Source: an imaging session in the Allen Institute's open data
# Layer 5 of visual cortex reports a film far more dependably when the mouse runs

A neuron in layer 5 of this mouse's primary visual cortex can stay silent through a scene time after time, and then answer it on most showings once the animal runs. When the mouse stops, the answer goes away again. Across 133 such neurons, one second of activity was enough to tell which second of a film was on the screen 30% of the time at rest and 70% of the time during running. Even a twitch of the running wheel came with a doubling of activity, but the full gain in accuracy came only with steady running.

The surprise is that the layer did not seem to change as a whole. Cells at 350 µm and below were two to three times as active during sustained running. Cells just above them, as a group, were hardly more active. The imaging may exaggerate that contrast, so it is less secure than the main effect.

## The cells and the experiment

Layer 5 is a main output of the cortex. Other work has shown that its pyramidal neurons fall into two broad classes. Smaller cells, commoner towards the top of the layer, send axons to other cortical areas and the striatum. Larger cells, commoner lower down, reach the superior colliculus, higher-order thalamus and brainstem. The Rbp4-Cre line used here labels both classes, with the calcium indicator GCaMP6f. It is this label, rather than their nominal depth, that places the cells in layer 5.

A 12-week-old female mouse watched films for 76 minutes, head-fixed on a wheel, with no task or reward. A two-photon microscope sampled eight planes, 250 to 425 µm deep, in one 400 µm wide patch of primary visual cortex, about 9.5 times a second. Of 306 outlined structures, 158 had clear calcium transients, the brief flashes that mostly mark bursts of spikes. They came to 133 cells once those seen more than once were merged. Here the 37 cells at 325 µm or shallower are called upper cells, and the 96 at 350 µm or below are called deep cells. That line was drawn after seeing the results. Most upper cells lay at 325 µm, and the few above may be dendrites.

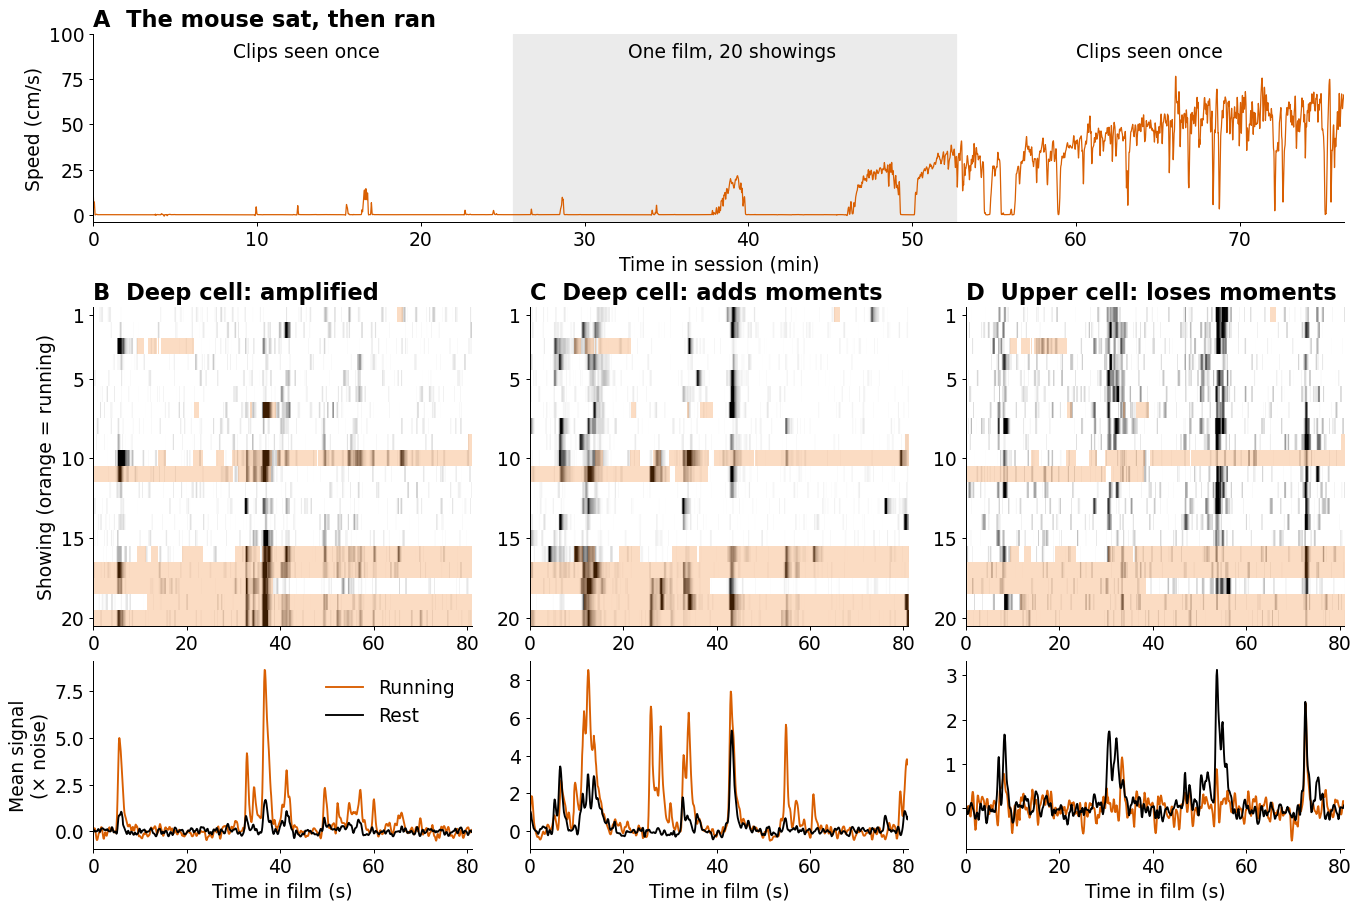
The mouse saw 55 clips once each, and in the middle of the session it saw one 81-second film 20 times in a row (panel A). It sat almost still for the first 38 minutes, then alternated between running and resting, and ran for most of the last 24 minutes. The alternation fell within the repeated film. Every moment of that film was therefore seen at least four times while running (above 3 cm/s, 21 cm/s on average) and at least ten times at rest. Six quiet minutes after the first long run help to separate the effect of running from the passage of time. Panels B to D show three cells, chosen as clear examples, with one row per showing and activity in black.

## Nearly every active cell has its own few seconds of film

Of the 133 cells, 130 followed the film more consistently than they did when the showings were shifted randomly in time. Each cared about very little of it. The median cell's largest response lasted 1.3 seconds, and the cell spent only 2.6 of the 81 seconds above half of its peak. At any moment about 2% of the cells were clearly active at rest, and 5.5% during running. The surrounding mesh of dendrites and axons, the neuropil, began to brighten about 0.1 seconds after a change of clip and peaked at 0.3 seconds, as expected of a visual response.

This sparseness is the standard result for visual cortex. A cell probably bursts only when the right pattern crosses its receptive field, and the indicator misses much of the weaker firing in between.

## Running turns occasional answers into dependable ones

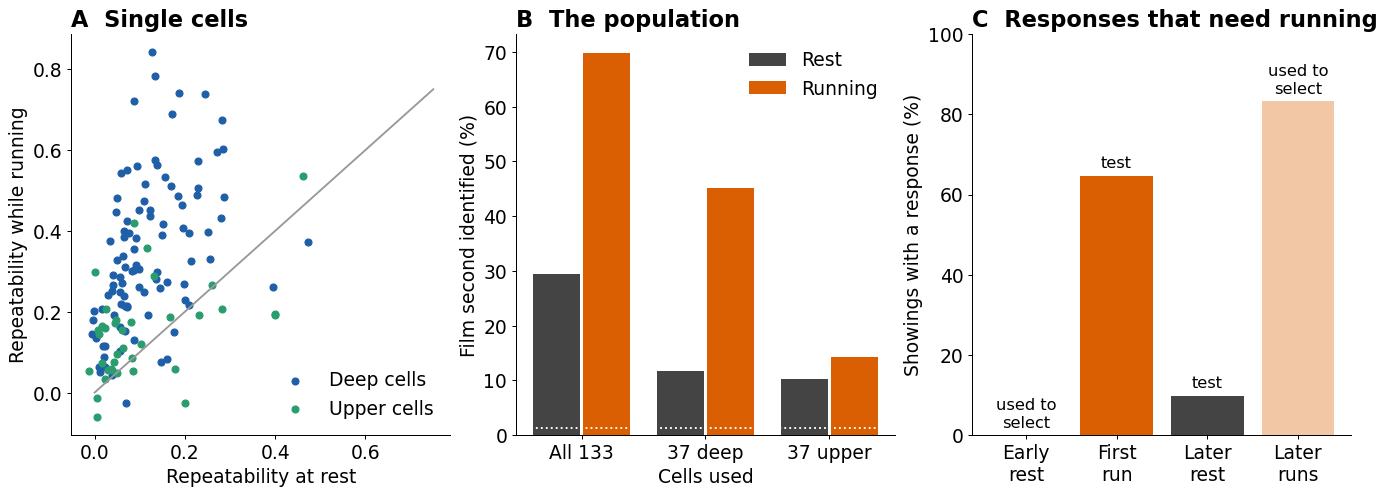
At rest, a cell's activity on one showing said little about its activity on another. The correlation between two showings, called repeatability in panel A, was 0.09 in the median cell. During running it was 0.26, and it was higher in 117 of the 133 cells. Responses picked out on three running showings came back on 75% of the other running showings, but on only 26% of resting ones. The reverse did not hold. The few responses that were dependable at rest came back 57% of the time in either state.

The population gained accordingly (panel B). Matching one second of activity against three other showings in the same state identified the correct second out of 81 in 30% of cases at rest and 70% during running. Guessing would give 1.2%. Part of this gain arises because larger transients stand further above the noise of the microscope. But with that noise discounted, the film still explained about twice as much of a deep cell's variation during running as at rest, 42% against 21%.

Movement of the brain is an unlikely cause. Outlines with no clear activity of their own were unchanged by sustained running. Where one cell appeared in two deep planes, running did not consistently shift the balance between its images, so the focus there held fairly steady. The neuropil's signal was subtracted from every cell, and the rise in activity was about the same without that subtraction.

Better coding during running is known from a large survey of mouse visual cortex, which attributed it to more reliable single neurons (Christensen and Pillow, 2022, Nature Communications). A likely contributor in this layer is acetylcholine. Cholinergic axons in visual cortex become active with locomotion. Stimulating them does not drive cortical cells by itself, but it enlarges the responses of layer 5 cells to their inputs (Yogesh and Keller, 2024, eLife). Acetylcholine was not measured here.

## Running uncovers preferences that rest keeps hidden

Running did not add activity evenly. In the half of the film that a deep cell cared least about across both states, it stayed nearly silent, with about 0.3 transients a minute at rest and 0.5 during running. At the moments it preferred at rest, its response grew 2.4-fold. The overall shape of a cell's preferences mostly survived. Among 63 cells that responded measurably in both states, the running and resting profiles had a median correlation of 0.90 after allowing for noise, and only four fell below 0.5.

Yet many cells also answered moments that they had seemed to ignore at rest. Fifty cells had between them 62 responses that never appeared at rest in the first nine showings but were regular in the last two long runs. The showings in between provide an independent test (panel C above). During the first long run, these responses appeared on 65% of their opportunities. In the rest periods that followed they appeared on only 10%. They switched on, off and on again with the animal's state, which slow learning or a drifting focus would not produce.

Even that 10% is above the 3% with which the same cells responded at an arbitrary resting moment. So the preference was probably there all along, too weak to show on most occasions. The simplest mechanism is a threshold. A cell receives input for more scenes than it reports, and running lifts the runners-up to the level that triggers a burst large enough for the indicator to show. There is a rival that this session cannot exclude. If the eyes sit differently or the pupil widens during running, the cell receives a somewhat different picture, and no eye measurements were available.

## The sustained boost appears mainly in the deep cells

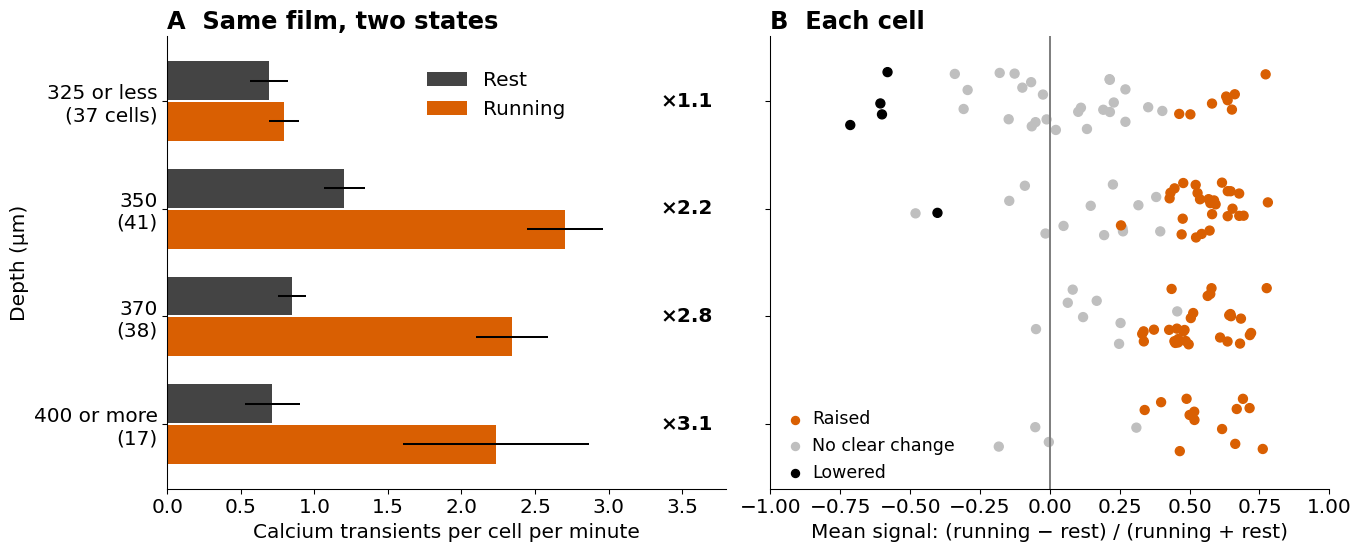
With the same film on the screen, deep cells went from 0.98 transients a minute at rest to 2.48 during running. Upper cells went from 0.69 to 0.79. The factor was 1.1 in the upper cells, 2.2 at 350 µm, 2.8 at 370 µm and 3.1 at 400 µm and below (panel A; bars show means and standard errors). Running significantly raised 70 of the 96 deep cells and lowered one. It raised 8 of the 37 upper cells and lowered four (panel B). The change with depth is a step rather than a slope. Among the deep cells, an individual cell's boost was unrelated to its depth, and the deepest groups owe their larger factors to lower resting rates.

The upper cells were not indifferent to running. Several lost some responses while keeping or gaining others, like the third example cell in the first figure. On balance, their resting responses kept 86% of their size, and their median repeatability rose from 0.05 to 0.14. At rest, 37 upper cells and 37 deep cells identified the second of film about equally well, at 10% and 12%. During running the upper cells reached 14% and the deep cells 45%.

The split appeared in each of the three long runs. It was already there in half a minute of brief runs before the repeated film, when deep cells gained 3.0-fold and upper cells 1.3-fold. It also held among cells with transients of similar size, where deep cells gained 2.3 to 3.0-fold and upper cells 1.0 to 1.5-fold.

However, the step falls exactly where one of the microscope's two beams takes over from the other. The upper planes caught faint copies of some deep cells' signals, probably from their ascending dendrites. Relative to the cell body, those copies were about a quarter weaker during running than at rest during the same film, and they also faded over the session. Locomotion is reported to leave the coupling of layer 5 cell bodies and dendrites unchanged (Francioni, Padamsey and Rochefort, 2019, eLife), so the loss may well be optical. Imposing a loss of 20 to 35% on the deep cells would cut their gain to between 2.0 and 1.6. It would take a loss of about half to bring them down to the upper cells. The difference is probably smaller than it looks, and a wholly optical origin is not excluded.

A tempting guess is that it reflects the two output classes, though intermingled classes would hardly give so abrupt a step. Deep cells had larger outlines, about 20 µm across against 17 µm. In prefrontal cortex, acetylcholine preferentially excites the layer 5 cells that project to the thalamus and brainstem (Gulledge, 2024, Journal of Neuroscience). If the same holds here, running would strengthen the visual message sent to subcortical targets more than the one sent to the rest of the cortex. Nothing in this session identifies where any cell's axon goes.

## Activity jumps with the first movement, and accuracy follows as the run builds

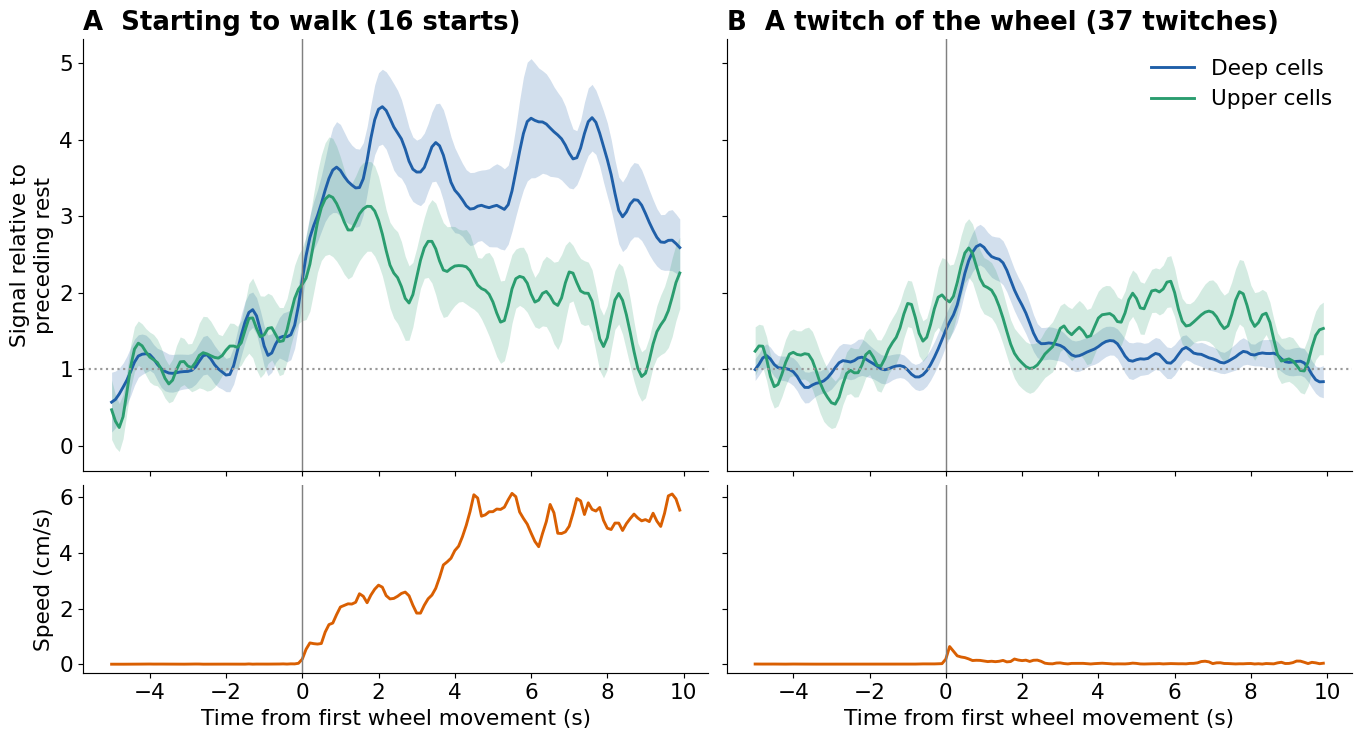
In the first second of a walk, with the wheel turning at only about 1 cm/s, the deep cells' signal was already 3.1 times its resting level (panel A). It rose at all 16 starts. Upper cells joined in at first, at 2.9 times, then sank towards twice their resting level over the next few seconds. During the repeated film they showed little or no gain above 10 cm/s. What sets the two groups apart is how they behave as running continues. The deep cells did not clearly anticipate the first movement of the wheel.

The mouse did not even have to walk. On 37 occasions it twitched the wheel and settled again, and the deep cells' signal rose 2.2-fold for about two seconds (panel B). For the 18 twitches within the repeated film, the signal was 1.7 times what the same scenes normally drew at rest, so a striking scene does not explain it. Inactive outlines brightened only slightly at starts and twitches.

Going faster brought no more activity. Deep cells gave 3.3 times their resting signal at 3 to 10 cm/s and 2.7 times above 25 cm/s. After the two long runs that ended within the film, most of the boost had gone within five seconds. The amount of activity thus behaves like a switch rather than a speedometer. This fits the finding that cholinergic axons in visual cortex signal whether the mouse is moving in a largely all-or-none way (Yogesh and Keller, 2024). It fits a burst of general arousal equally well, and the twitches suggest that locomotion itself is not required.

The quality of the message changed more gradually. Matched against running showings, the population identified the second of film 38% of the time while the wheel crept at under 3 cm/s and 47% just after twitches. It reached 60% at 3 to 10 cm/s and 72% above that. At a creep, deep cells were about 2.5 times as active as at rest at preferred and other moments alike. Above 10 cm/s, their signal grew 3.6-fold at the moments they preferred while running and only 1.2-fold at the others. The first movements may bring a broad excitation that steady running confines to the preferred scenes. Each slow range holds only about a minute, much of it early in a run, so speed and time spent running cannot be separated.

In the final 24 minutes the mouse ran 93% of the time, at 44 cm/s on average, yet deep cells produced only 1.5 transients a minute. They were still at least twice as active as in the few pauses. The clips were different by then and the cells had lost contrast against the background, so this decline cannot be assigned to the circuit.

## Earlier showings leave almost no mark

Against these large effects of state, twenty showings of one film did very little. At rest, the first showing drew only 5% more activity than the average showing. Resting transients became about a tenth rarer in the later showings, which fading of the image could explain. Resting cells produced 0.87 transients a minute during clips seen once and 0.89 during the repeated film, although the content differed and the mouse may have seen either on earlier days.

A cell's previous answer did not clearly shape its next one either. At moments where a resting cell responded intermittently, it responded 40% of the time if it had done so on the previous showing and 38% of the time if it had not, a difference within chance. The population's resting pattern was about as similar between showings 16 or more minutes apart (correlation 0.14) as between consecutive ones (0.15).

Whatever adaptation a brief response causes has probably worn off when the scene returns 81 seconds later. Adaptation from one scene to the next could not be isolated, because their order never changed. Since this mouse ran more as time passed, a comparison of early and late showings that ignored the wheel would suggest that the code had drifted or improved with practice. Behaviour is known to contribute to apparent drift in this way (Sadeh and Clopath, 2022, eLife).

## Pairs of cells fluctuate almost independently, with faint lasting partnerships

The fluctuations of two cells around their usual responses had a mean correlation of 0.016 at rest and 0.012 during running, figures that imaging noise and the subtraction of neuropil pull downward. Weak links still add up: at rest, the summed fluctuations of two random halves of the population correlated at 0.54.

What cells shared had some structure. Pairs that preferred the same moments of the film tended to fluctuate together at rest (a correlation of 0.19 across pairs). They also tended to be active together during the quite separate clips seen once (0.24). Shuffling the cells' identities never gave more than 0.04. Beyond 40 µm, distance said nothing about whether two cells liked the same moments.

These partnerships probably reflect shared inputs among cells scattered through the patch. Whether they persist without a stimulus is unknown, because the session held only a few seconds with no film.

## What this session shows

In this one mouse, layer 5 cells kept narrow visual preferences that were stable over the 27 minutes of the repeated film. How often those preferences were expressed followed the animal's state. Activity rose within about a second of the first movement and was most dependable in steady running. A recording made only at rest would have described these cells as unreliable and missed some of their responses altogether. That acetylcholine drives the change is an inference from other work. That it favours the cells projecting out of the cortex is a guess, which labelling cells by their targets could test.

